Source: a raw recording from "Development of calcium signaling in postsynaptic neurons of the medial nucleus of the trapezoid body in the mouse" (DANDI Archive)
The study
The medial nucleus of the trapezoid body (MNTB) is an auditory brainstem relay of glycinergic neurons, each driven by a giant glutamatergic synapse, the calyx of Held. The authors imaged calcium in slices from mice aged one day to three weeks, spanning hearing onset (about day 12), while giving receptor agonists or trains of electrical stimuli.

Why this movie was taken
It is one of many recordings made to compare calcium signalling across receptors and ages; it was not chosen for what it shows and may be uneventful. MNTB in a slice from a female mouse, postnatal day 8. DHPG, an agonist of group I metabotropic glutamate receptors, is applied in a run that also tests the blockers MPEP and 'JNJ'; times, order and doses are not stored. Widefield GCaMP fluorescence, brighter when calcium rises. Left: fluorescence, not corrected for bleaching. Right: change from the first 40 s, roughly corrected for bleaching (dark grey none, black -9%, white +27%); paired light and dark edges there suggest tissue movement, slowly darkening cells may be bleaching, and bands or uniform shifts may be optical. Motion is not corrected. 100 frames, 0 to 1487 s, about 15 s apart (one in 5 raw frames), so brief events may be missed. Scale not recorded.

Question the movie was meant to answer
Does calcium in MNTB neurons change during the run with DHPG and the blockers, and if so, when and in which cells?

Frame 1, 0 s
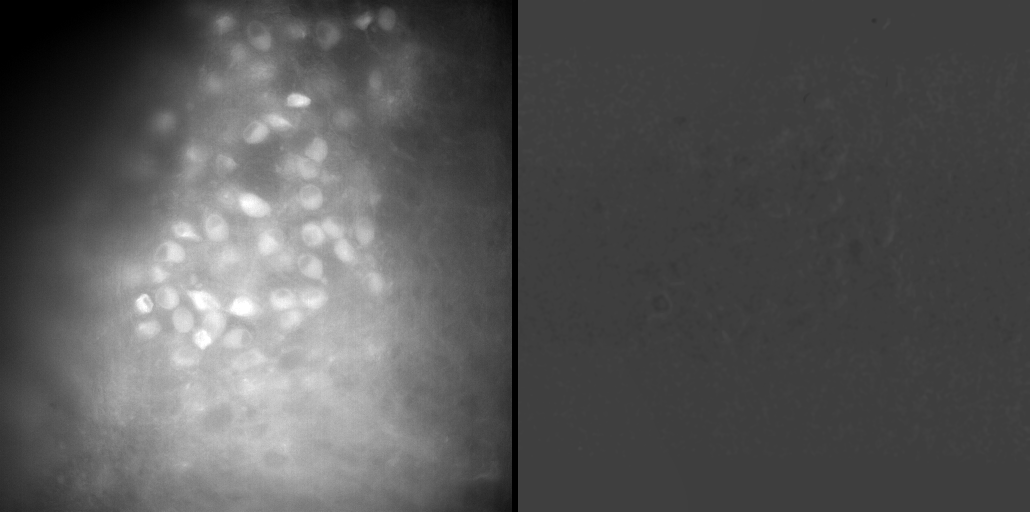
The principal neurons of the MNTB sit here at rest, a cluster of rounded, closely packed somata that in the intact brain turn excitation from the calyx of Held into fast glycinergic inhibition of other auditory nuclei. At postnatal day 8 the mouse cannot yet hear; before hearing, this pathway is known to be driven by bursts originating in the cochlea, an input the slice has lost.

DHPG should bypass the calyx and activate group I mGluRs directly. These typically couple through Gq and phospholipase C to IP3, releasing calcium from the endoplasmic reticulum, often followed by entry across the membrane. MPEP blocks mGluR5, and "JNJ" is probably an mGluR1 antagonist, so the run asks which receptor carries the response.

GCaMP fills the cytoplasm and leaves a paler, off-centre nucleus in many cells, as expected of healthy neurons with nuclear exclusion. A few compact somata are much brighter, which could mean high resting calcium, stronger expression or poor health; one image cannot separate these. Dark, soma-sized gaps in the glowing tissue beyond the cluster are probably cells lacking the indicator. The change map is nearly flat, as it must be near its own baseline, so no response is evident yet.

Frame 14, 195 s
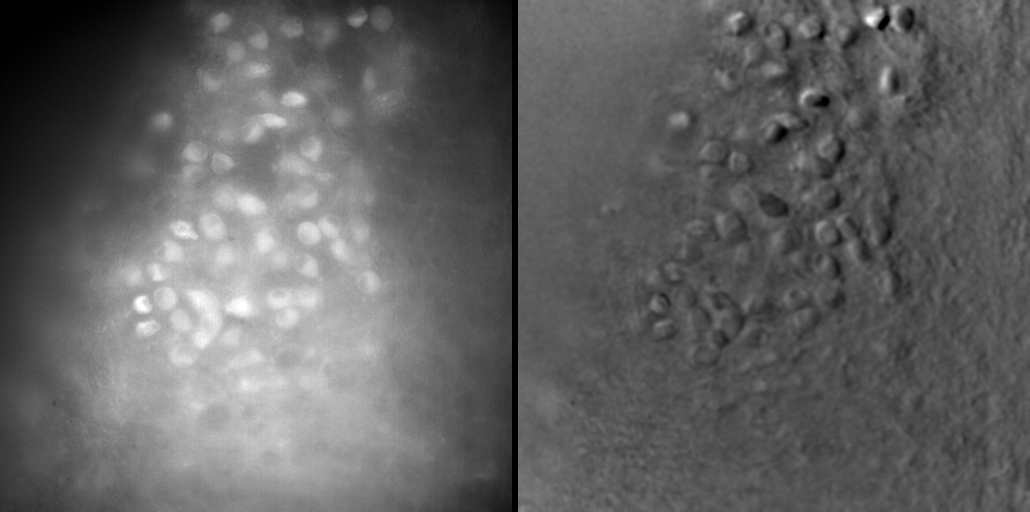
The MNTB neurons show no convincing shared calcium response over these three minutes, although the solution bathing them has probably changed. From about 135 s a faint glow builds over the whole slice. It adds at least as much light to nearly cell-free tissue as to the somata, so it is not GCaMP responding; a faintly fluorescent compound washing in fits better. In other slices of this series given DHPG alone, a similar glow begins at about the same time, so it probably marks agonist arrival.

Gq-driven store release should then lift many somata within seconds to tens of seconds, as somata did in a P7 slice given DHPG alone. Here soma contrast against its surroundings takes no such step, so any response was small, brief or blocked.

One oval soma at the cluster's edge, evenly filled with no pale nucleus, swells: it is about a fifth wider and slightly dimmer by 195 s, with its outline still sharp. The change starts before the glow and suggests a cell failing to control its volume.

Elsewhere the tissue slides slowly, giving somata paired light and dark edges, and also shifts through focus. One isolated outlying cell brightens as it sharpens, so I would not call this calcium release. A very bright central neuron darkens evenly, from bleaching, defocus or falling calcium.

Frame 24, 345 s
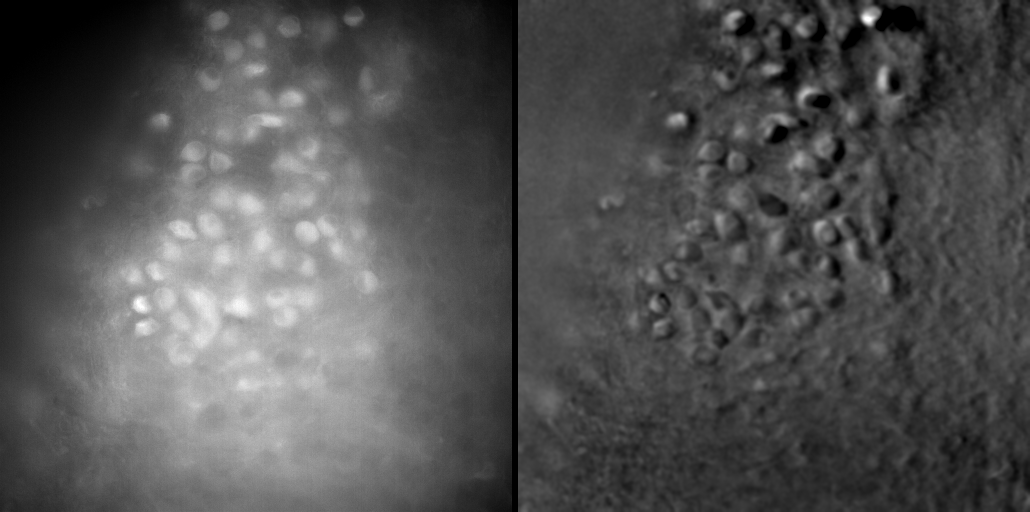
One MNTB soma bursts or leaks, while the other neurons still show no shared calcium rise. The swelling cell at the cluster's edge, beside a brighter neighbour, keeps widening and dimming until at 285 s it is round and nearly half again as wide as at the start. At 300 s only a dim, blurred ghost remains, and by 315 s it is gone, leaving a dark soma-shaped patch on the map. A sharp outline during the swelling, followed by loss within about 30 s beside an intact neighbour, fits osmotic swelling and membrane rupture better than defocus or a fall in calcium. Swelling began before the tissue glow, so it need not be due to DHPG.

At 300 s the whole tissue lurches by about a sixth of a soma width and returns by 315 s, perhaps from a disturbance of the bath; the strong edges at that moment are not a calcium transient.

The glow ends between 315 and 345 s. It fades in nearly cell-free tissue too, so it is not falling neuronal calcium; probably the compound that marked the drug solution is washing out. If that was DHPG, its first exposure lasted roughly three minutes without a visible group response. The isolated outlying cell gains brightness slowly throughout as it comes into focus, with no step at the glow's start or end.

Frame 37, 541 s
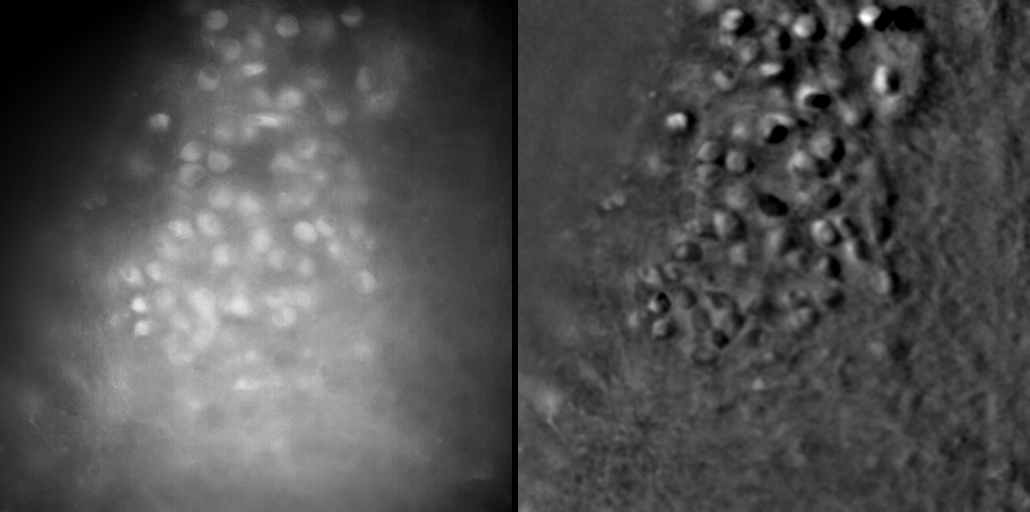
The MNTB neurons remain without a coordinated calcium rise. Most somata keep the same paired edges, which deepen a little as the tissue slides slowly on, with no shared onset that would mark a delayed response.

One soma in the sparser end of the cluster is the exception: it goes from a split light-and-dark pattern to bright across most of its body, building from about 406 s and still bright at 541 s. A slow, sustained calcium elevation could do this, but the cell also looks rounder and its pale nucleus disappears from view, so refocusing to another depth is at least as likely. Its neighbours do not join in.

Outside the cluster, a blurred bright body and a thin process running from it persist without flashing, giving no sign of activity. The soma that vanished by 315 s has not reappeared, which favours lasting loss over a brief displacement. If the glow that ended by 345 s marked DHPG, this is washout, and no late or slowly building response follows it; weak mGluR coupling still cannot be told from blockade.

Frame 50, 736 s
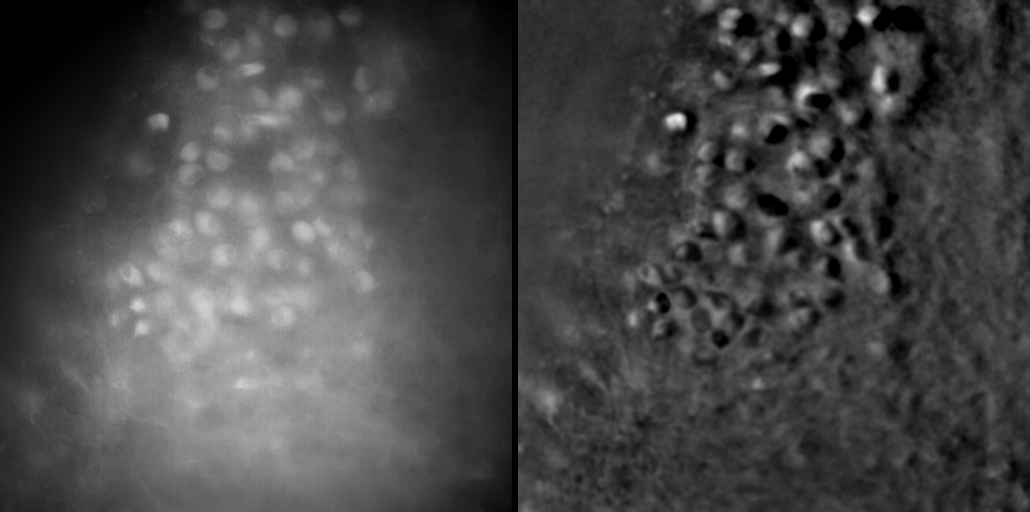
The MNTB neurons still show no shared calcium rise, now twelve minutes into the run. Nearly every soma keeps the pattern it had at 541 s, its paired edges only slightly stronger as the tissue creeps on. No group of cells brightens together, as would be expected if DHPG were releasing stored calcium widely.

The exceptions are local and slow. A small body at the outer margin of the cluster, beside the brightest somata, becomes distinct; it has been gaining brightness steadily since early in the run, with no sudden onset. It also sharpens in the fluorescence, so it has probably been coming into focus, though a slow calcium rise in one cell or swollen process is possible. The isolated outlying soma brightens a little further, by about an eighth, while a faint pair of bodies nearby blurs and fades. Opposite changes in neighbours, without recovery, suit a slow shift in depth better than signalling.

The slight darkening at 736 s crosses cells and cell-poor tissue alike and lifts again in the next sample, so it is a flicker of the light rather than falling calcium.

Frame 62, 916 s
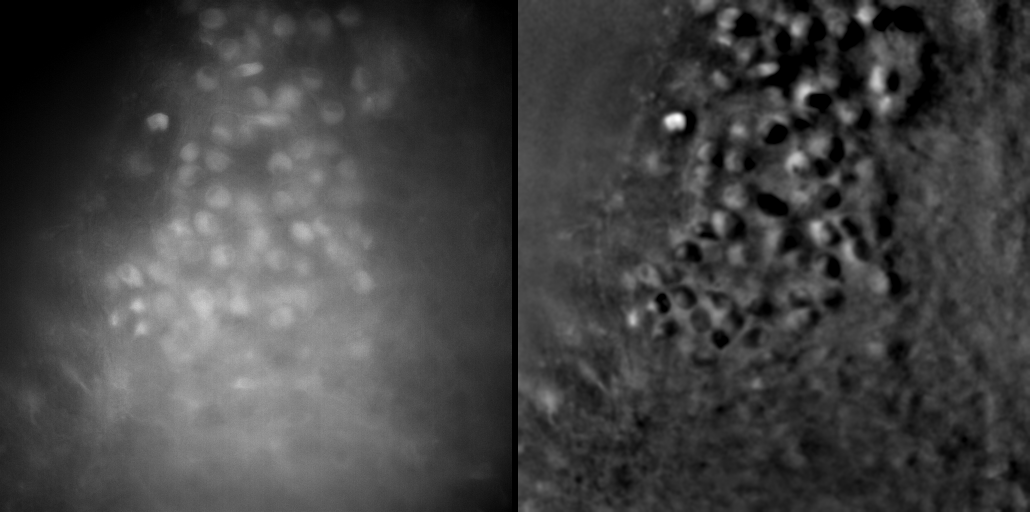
The MNTB neurons pass another three minutes without a shared calcium rise. Nearly every soma keeps its 736 s pattern, and no group of cells brightens and recovers, though transients lasting a few seconds could fall between samples.

The isolated outlying soma is the most active-looking cell: it completes a rise of about a quarter that began near 690 s, levels off at about 810 to 860 s, and is no higher at 916 s. Store release through group I mGluRs often starts within seconds and then decays or oscillates, whereas this climb takes two minutes. The cell's outline also becomes fuller and sharper, so refocusing is likelier, though slow calcium entry or failing clearance in a single cell remains possible. No tissue glow accompanies it, so it does not coincide with a probable drug exposure. The small body beside the brightest somata also strengthens steadily, by roughly a quarter, and thin processes outside the cluster become a little more distinct, in keeping with a continuing shift in depth.

The darkening at 916 s is broad and crosses cell-poor tissue, so it is probably a flicker of the light rather than a fall in neuronal calcium.

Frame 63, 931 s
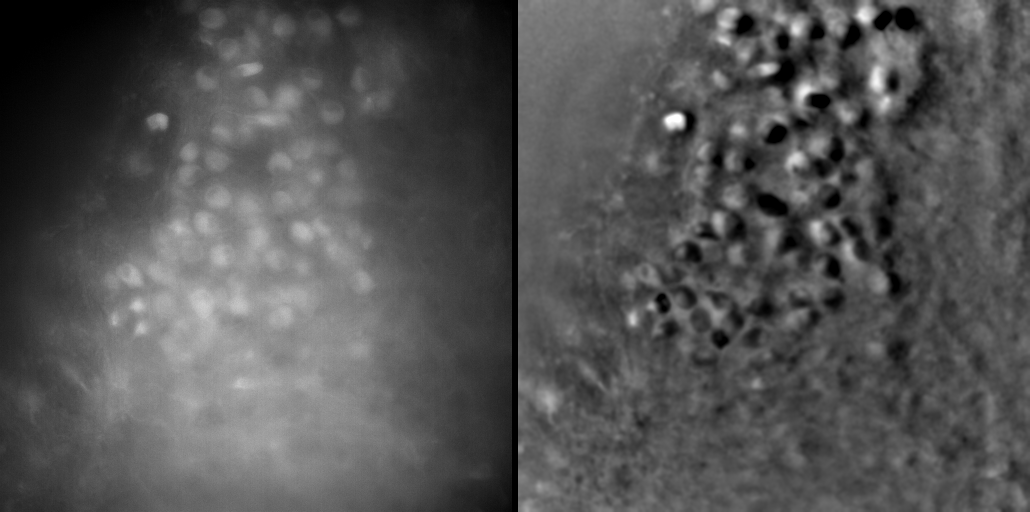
The bathing solution has probably changed again, but the MNTB neurons do not visibly respond across these 15 seconds. The same somata keep their paired edges, and neither the isolated outlying soma nor the small body beside the brightest cells changes beyond the shared shift in background.

What does change is a lightening of the whole map, strongest in the dim, nearly cell-free tissue and weaker within the cluster. Calcium release through group I mGluRs should do the opposite, raising GCaMP fluorescence most in the somata that express it. Here a similar amount of light is added almost everywhere, which makes the largest fractional difference where the tissue is darkest. Part of the step is recovery from the flicker at 916 s.

The glow from about 135 to 330 s had the same character and a similar size. Other slices tested with DHPG and these blockers also glow twice at about these times, and slices given DHPG alone glow once. The step therefore probably marks the start of a second agonist exposure, perhaps with a blocker present, through a faintly fluorescent compound in the solution. The file does not record this, and one sample after onset is too early to rule out a slower response.

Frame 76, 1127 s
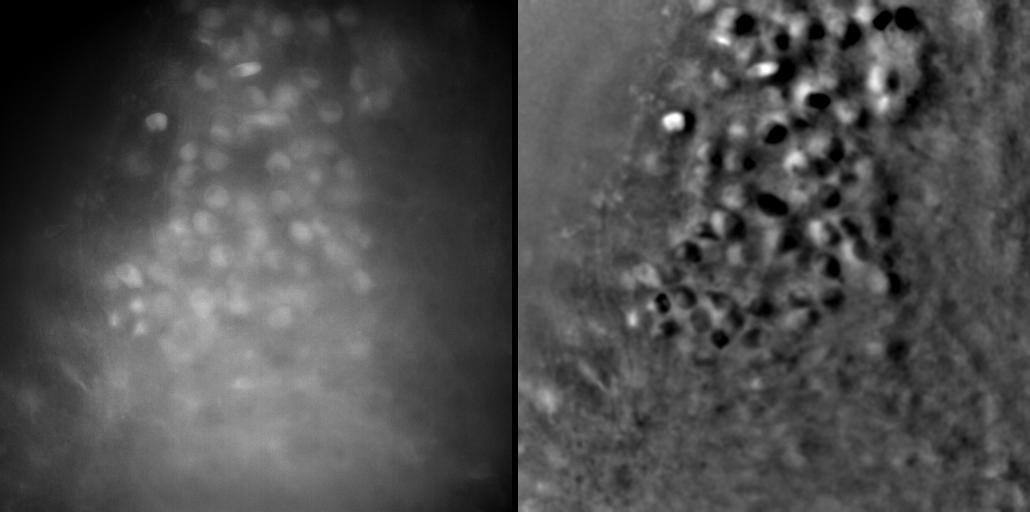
The MNTB neurons show no shared calcium rise through what is probably a second agonist exposure. The glow that began at 931 s strengthens until about 1066 s and is fading by 1127 s, a course close to the first one and repeated in other slices of this series. That repetition favours a faintly fluorescent drug solution washing in and starting to wash out over randomly unstable light. During it the somata take no common step against their surroundings.

The one timed candidate is a narrow, elongated body at the sparser end of the cluster, which brightens by about a fifth from about 980 s to 1127 s, while the glow is on. A slow group I mGluR calcium rise in one flattened cell could do this. However, the body also lengthens and sharpens, a paler region appears at one end, and a thin, streak-like structure nearby strengthens too, while rounded somata around them do not join in. It brightened even more during the first minutes of the run and did not fall back at once when the first glow ended. A continuing shift in depth therefore remains likelier.

The isolated outlying soma fades slowly from its earlier peak, by about a seventh, without oscillating.

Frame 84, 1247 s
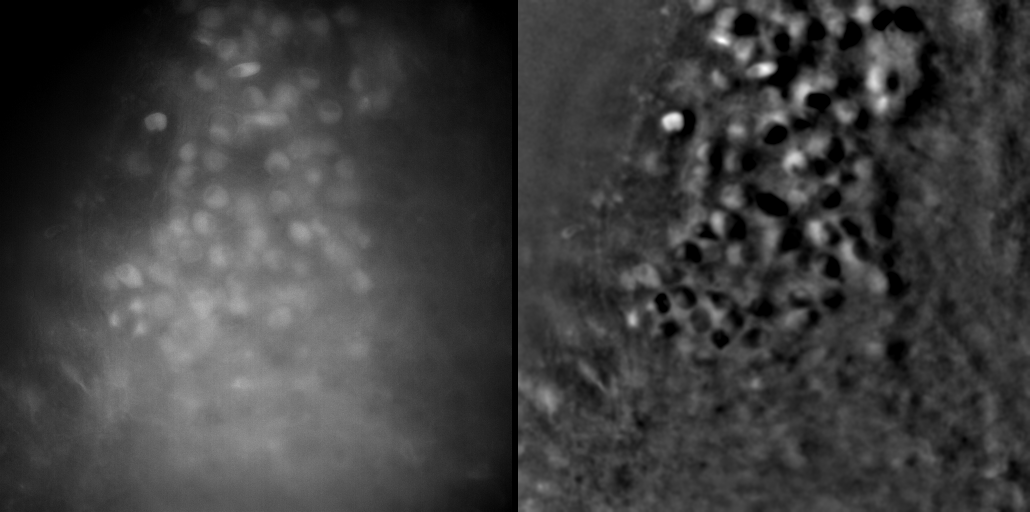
The MNTB neurons show no visible calcium response over these two minutes, as the second glow finishes. The whole map darkens gradually, most clearly in the cell-poor tissue beside the cluster, and most of the added light has gone by about 1190 s; slower fading continues to 1247 s. Because cell-free tissue loses as much light as the somata, this is not falling neuronal calcium. It is probably the fluorescent compound washing out, and the principal neurons mark its departure with no rebound or recovery as a group.

The elongated body at the sparser end peaks at about 1130 to 1140 s and then dims by a few percent. Its rise and slow fall roughly follow the glow, which keeps it the best single-cell candidate for an agonist response. But its outline is still changing, with the paler region at one end more obvious, so it has not simply returned to its earlier state, and a shift in depth explains it at least as well.

The isolated outlying soma also dims by only a few percent, without oscillation, and the glow's end leaves no mark on it. That is compatible with bleaching in a cell now held in focus.

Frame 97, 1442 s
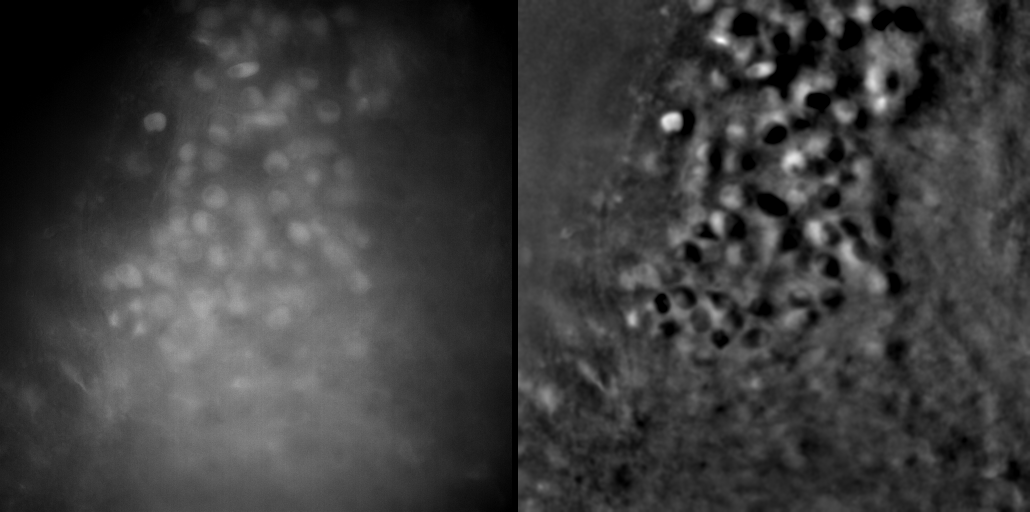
The MNTB neurons show no visible calcium response over these three minutes, and with the run nearly over no sampled frame has shown a shared rise. The somata keep their 1247 s pattern as the tissue slides slowly on. The isolated outlying soma and the elongated body at the sparser end remain bright but each dims by about a tenth in the fluorescence. Bleaching and a little more movement can account for most of that, so I would not call either change calcium recovering.

At 1442 s the light dips in broad bands across both ends of the field, cells and cell-poor tissue alike, and the bands lift in the next sample. They ignore cell boundaries and are optical.

If the two tissue-wide glows marked DHPG, this quiet stretch is washout, and the neurons were exposed twice without a visible group response. Group I mGluRs then probably raised somatic calcium too weakly or briefly to detect here. In other work mGluR5 is reported both before and after the synapse in the MNTB (PMC13648617), so a missing somatic signal need not mean a missing receptor. Blockade during both exposures is also possible, so this run cannot say whether mGluR1 or mGluR5 is functional in these cells.

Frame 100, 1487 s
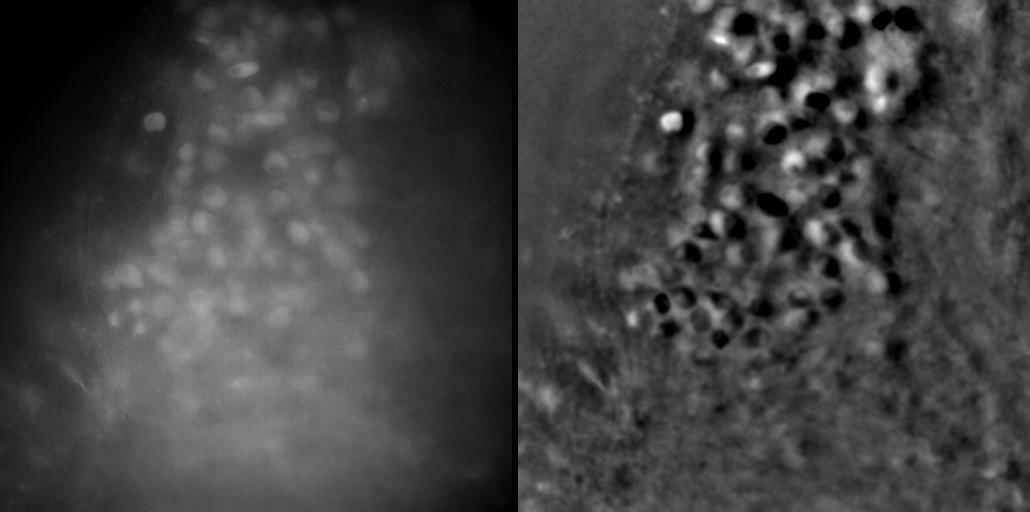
The MNTB neurons end the run without a visible calcium response; over these last 45 seconds each soma keeps its 1442 s pattern. The isolated outlying soma is still bright at 1487 s, and the elongated body at the sparser end has only dimmed slightly further, in line with its slow fade.

The only broad change is that the bands of dimming at 1442 s lift again, smoothly and without following cell outlines, which confirms an optical cause.

Over the run, lasting single-cell changes mostly accompanied tissue shift or refocusing, and one soma swelled and was lost by 315 s, probably by rupture. Two tissue-wide glows, at about 135 to 330 s and 931 to 1190 s, probably mark two exposures to the agonist solution. Neither brought a shared step in the somata, so the sampled frames give no evidence of a group I mGluR calcium signal in these P8 neurons. Brief transients could have been missed, and without recorded drug times weak coupling cannot be told from block by MPEP or JNJ.

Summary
MNTB principal neurons normally turn excitation from the calyx of Held into glycinergic inhibition. DHPG should bypass the calyx: group I mGluRs typically act through Gq and IP3 to release stored calcium, which GCaMP would report as brighter somata. No such shared rise appears in the sampled frames.

Twice a faint glow spreads over the whole slice, from about 135 to 330 s and from 931 s to about 1190 s. It adds as much light to cell-free tissue as to somata, so it is not neuronal calcium. Similar glows occur twice in other slices run with these blockers and once in slices given DHPG alone, so they probably mark the agonist solution. The somata take no common step in either.

The tissue slides by about half a soma width over the run and shifts through focus, so several of the brightest early somata, including the large central one, are no longer distinct by 541 s. One edge soma swells from the start, is nearly half again as wide at 285 s, a dim ghost at 300 s and gone by 315 s.

The isolated outlying soma brightens in stages to a peak at about 810 to 860 s, then fades by about a quarter. A narrow body at the sparser end brightens by about a fifth from about 980 to 1127 s and then fades slowly. By the end, dark patches mark many original soma positions beside bright ones, mainly because cells moved or left focus.

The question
The movie answers this in part. No coordinated calcium change is visible at any sampled time, including both probable agonist exposures. In a P7 slice of the series given DHPG alone, somata did brighten within tens of seconds of the glow, so a response of that kind would have been visible here. The narrow body is the best-timed candidate for an individual response, but its changing outline makes refocusing at least as likely; the outlying soma's main rise falls between the exposures.

This is only moderate evidence against a response. The cells in focus at 0 s are not all those in focus later, rises of a few percent could be hidden by movement, and transients could fall between samples. The exposure times are inferred, so weak coupling cannot be separated from block by MPEP or JNJ, or the contributions of mGluR1 and mGluR5 compared.

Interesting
1. One edge soma, with no visible nucleus from the start, swelled with a sharp outline, dimmed and vanished within about 30 s. This fits osmotic swelling and rupture well; since it began before the first glow, slicing damage is a likelier cause than DHPG. A membrane-impermeant death dye would confirm it.

2. The narrow body rose during the second glow and faded afterwards, while rounded somata beside it did not. It could be an mGluR response in a different cell type or a cell brought into focus, which I think likelier. A calcium-insensitive red marker for ratio imaging, then cell-type staining, would separate these.

3. The glow may give a clock for drug exposure that the file lacks. Its source is not shown: a fluorescent drug or breakdown product is a guess. Imaging the solutions alone, and a run without agonist, would test it, and a depolarising potassium pulse would show which cells could have reported a response.

